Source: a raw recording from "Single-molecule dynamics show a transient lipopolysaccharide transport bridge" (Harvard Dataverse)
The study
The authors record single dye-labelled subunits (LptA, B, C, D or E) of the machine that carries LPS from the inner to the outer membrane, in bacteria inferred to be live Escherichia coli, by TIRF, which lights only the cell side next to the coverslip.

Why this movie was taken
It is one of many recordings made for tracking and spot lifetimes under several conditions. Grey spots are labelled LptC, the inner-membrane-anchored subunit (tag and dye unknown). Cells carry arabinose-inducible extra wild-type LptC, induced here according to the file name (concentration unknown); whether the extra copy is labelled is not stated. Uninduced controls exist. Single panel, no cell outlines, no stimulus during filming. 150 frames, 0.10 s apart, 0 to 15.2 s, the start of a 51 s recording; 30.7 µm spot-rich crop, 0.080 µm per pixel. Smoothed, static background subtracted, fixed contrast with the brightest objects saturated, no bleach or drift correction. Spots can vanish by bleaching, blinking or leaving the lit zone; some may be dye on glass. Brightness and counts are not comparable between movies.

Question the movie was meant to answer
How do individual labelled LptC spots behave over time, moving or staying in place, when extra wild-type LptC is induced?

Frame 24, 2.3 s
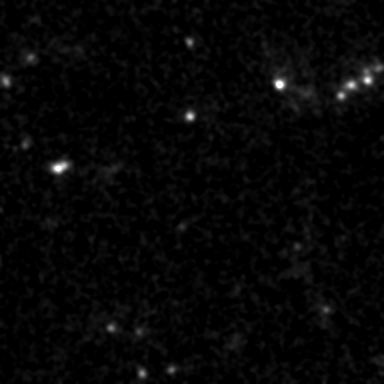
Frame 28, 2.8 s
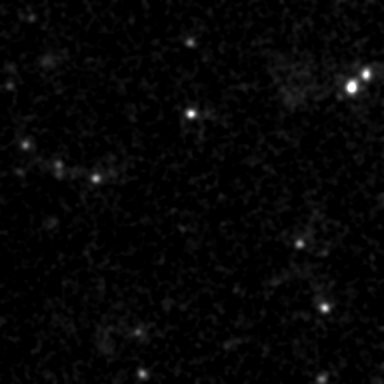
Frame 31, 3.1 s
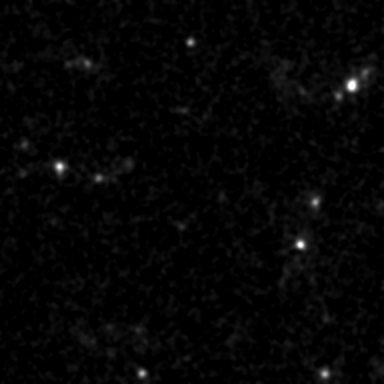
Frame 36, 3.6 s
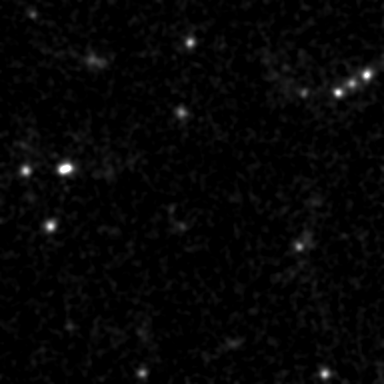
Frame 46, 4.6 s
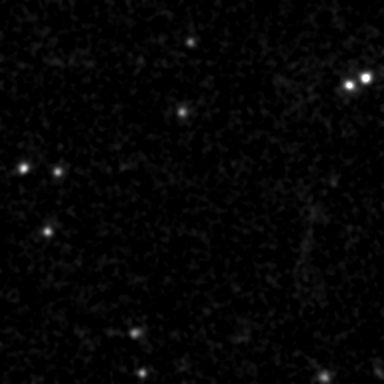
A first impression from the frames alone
A second recurrent LptC site lies in the same cell, away from the rod end. Compact LptC appears near one place in this rod at about 2.1-2.7, 6.2-6.5, 8.1-9.1, 12.6-13.9 and faintly at 14.7 s. The summary reported recurrence only at the rod end. If one rod has two separate preferred sites, trapping at a pole or an overlap of two cell ends cannot explain both. Long-lived outer-membrane LptD/E (or LptDE-LptA) sites that recapture LptC are one guess. A contact patch where the membrane lies closest to the glass is another.

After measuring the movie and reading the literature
Second LptC "site" is a scattered zone
In one bacterium, single LptC molecules stopped six times in one stretch of the cell, but at places up to 0.8 micrometres apart, so this is not one fixed second site, and a weakly preferred zone is possible but unproven.

The tests that could settle a preferred zone cannot be run here: a second-colour LptD/E label, the full 51 s, a blinking control and an outline of this cell. What follows concerns six visits, in one rod, in one movie.

LptC sits in the inner membrane and joins a bridge that carries LPS to the outer membrane. Held molecules look sharp; free ones blur. The first reader saw sharp LptC return to one part of a rod, 1.5-2 µm from an end site, and proposed a second preferred site.

The returns are real: six tracks between 2.0 and 14.9 s, with no peaks there in 37 spot-free frames and no tracks there in ten shuffled controls. Those controls did give 1-8 tracks elsewhere in the box, so a short, dim track outside the zone may be false.

They are not one fixed place. All 15 of 15 pairs of visits lie farther apart than immobile spots injected at one point; the scatter is 0.36 µm, against at most 0.040 µm for injected spots and 0.025 µm for real fixed spots. Two peaks appear together, but dimly and in only two frames, so a single moving anchor is unlikely rather than excluded.

Is the zone preferred? If all visits are independent, yes, mildly: p is about 0.01-0.03 under uniform or haze weighting and 0.05-0.10 under haze-squared. This speaks against pure chance, but the zone was chosen after looking. If three dim reappearances are one molecule, p is 0.23-0.48; if all four are, 0.72-0.86 (6 px). The four dim tracks shift 0.74 µm one way over 9.4 s, which suits one blinking, moving molecule, but identity is untested.

A contact patch is a weak rival: injected spots of peak 45 or more are found in 97-100% of frames at every tested point along the rod, although weaker lighting itself was not tested. The same-cell premise is loose, since rods adjoin and part of the end group lies over a neighbour.

In 5 of 5 other movies, induced and uninduced, later spots land near earlier ones more than a rough null predicts. Blinking, glass dye and cell shape could do this, so it is not a repeat.

The best account is LptC held briefly at several points, with grouping by chance and repeat sightings. The holding is seen; its cause is not. LptDE anchoring is inference, consistent with randomly placed LptD islands (PMC11912417) and with bridged inner-membrane proteins following outer-membrane islands (PMC5852019). The source text could not be opened. A short, spot-rich excerpt could by itself make a few visits look like a preference.

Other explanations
1. Preferred zone about 0.7 µm wide (several anchors). For: grouping p about 0.01-0.03 for independent visits under two of three nulls. Against: post hoc; lost after merging (p=0.23-0.86 at 6 px); usually absent at 4 px. About 15%.
2. One moving anchor recapturing LptC. For: dim chain drifts steadily. Against: two peaks together in frames 134 and 136; bright tracks f21 and f125 lie off the chain. The pair is dim and in 2 frames only, so not decisive. About 6%.
3. One fixed anchor. Against: a check (15 of 15 pairs). Under 1%.
4. TIRF contact patch. For: haze rises from about 11 at y=48 to 16-17 at y=80-88. Against: injected spots of peak 45 or more are found in 97-100% of frames at all seven points tested along the rod; at peak 30, 84% in the zone against 68-81% elsewhere. This tests detection, not weaker lighting itself. My first draft called detection easiest here; this test does not support that. About 1%.
5. Separate overlapping cells. For: adjoining rods. It weakens the one-cell premise. About 3% as whole cause.
6. Dye on glass. Against: fixed reference spots persist 150 frames with 0.2-0.34 px sd. About 2%.
7. Noise, drift or display. Against: checks. About 1%.

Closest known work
PMC11912417 (opened, passages), nearest opened: 3D-SIM shows LptD in islands randomly distributed over the E. coli outer membrane; LPS and OmpF immobile. Same: several scattered anchors per cell are expected. Differs: no LptC, no single-molecule visits.
PMC5852019 (opened, passages): single-molecule TIRF; the inner-membrane protein TolA slows and clusters like outer-membrane islands when colicin E9 bridges the membranes. Differs: not Lpt; no repeat visits by successive molecules in passages read.
PMC12498426 (opened, passages): LptC in vitro; no in-cell positions in passages read.
PMC10842706 (source, could not be opened).
PMC5147803 (not opened; abstract): confined TonB and FepA in live E. coli.
Left as new: only unproven return of LptC to a zone; nothing established.

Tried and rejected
Repeated frames: none near-identical in succession. Drift: too small. Fixed single site: rejected using injected and real fixed spots. Contact-patch detection bias: little, by injection. Random-position nulls with and without merging and with the doubtful track removed: mixed. The F value and rank-correlation p in a check ignore time correlation and are not relied on. MSDs are too short to classify motion. Pair-return excess elsewhere cannot be assigned to recapture.
Processing: smoothing, contrast and 8-bit saturation affect the bright tracks; the fit allows for saturation. Static background subtraction could not create spots that appear and vanish. Overlap in projection could put different rods or membrane depths together. The 15.2 s excerpt and spot-rich crop could make a few visits look like a preference; this is a live concern.

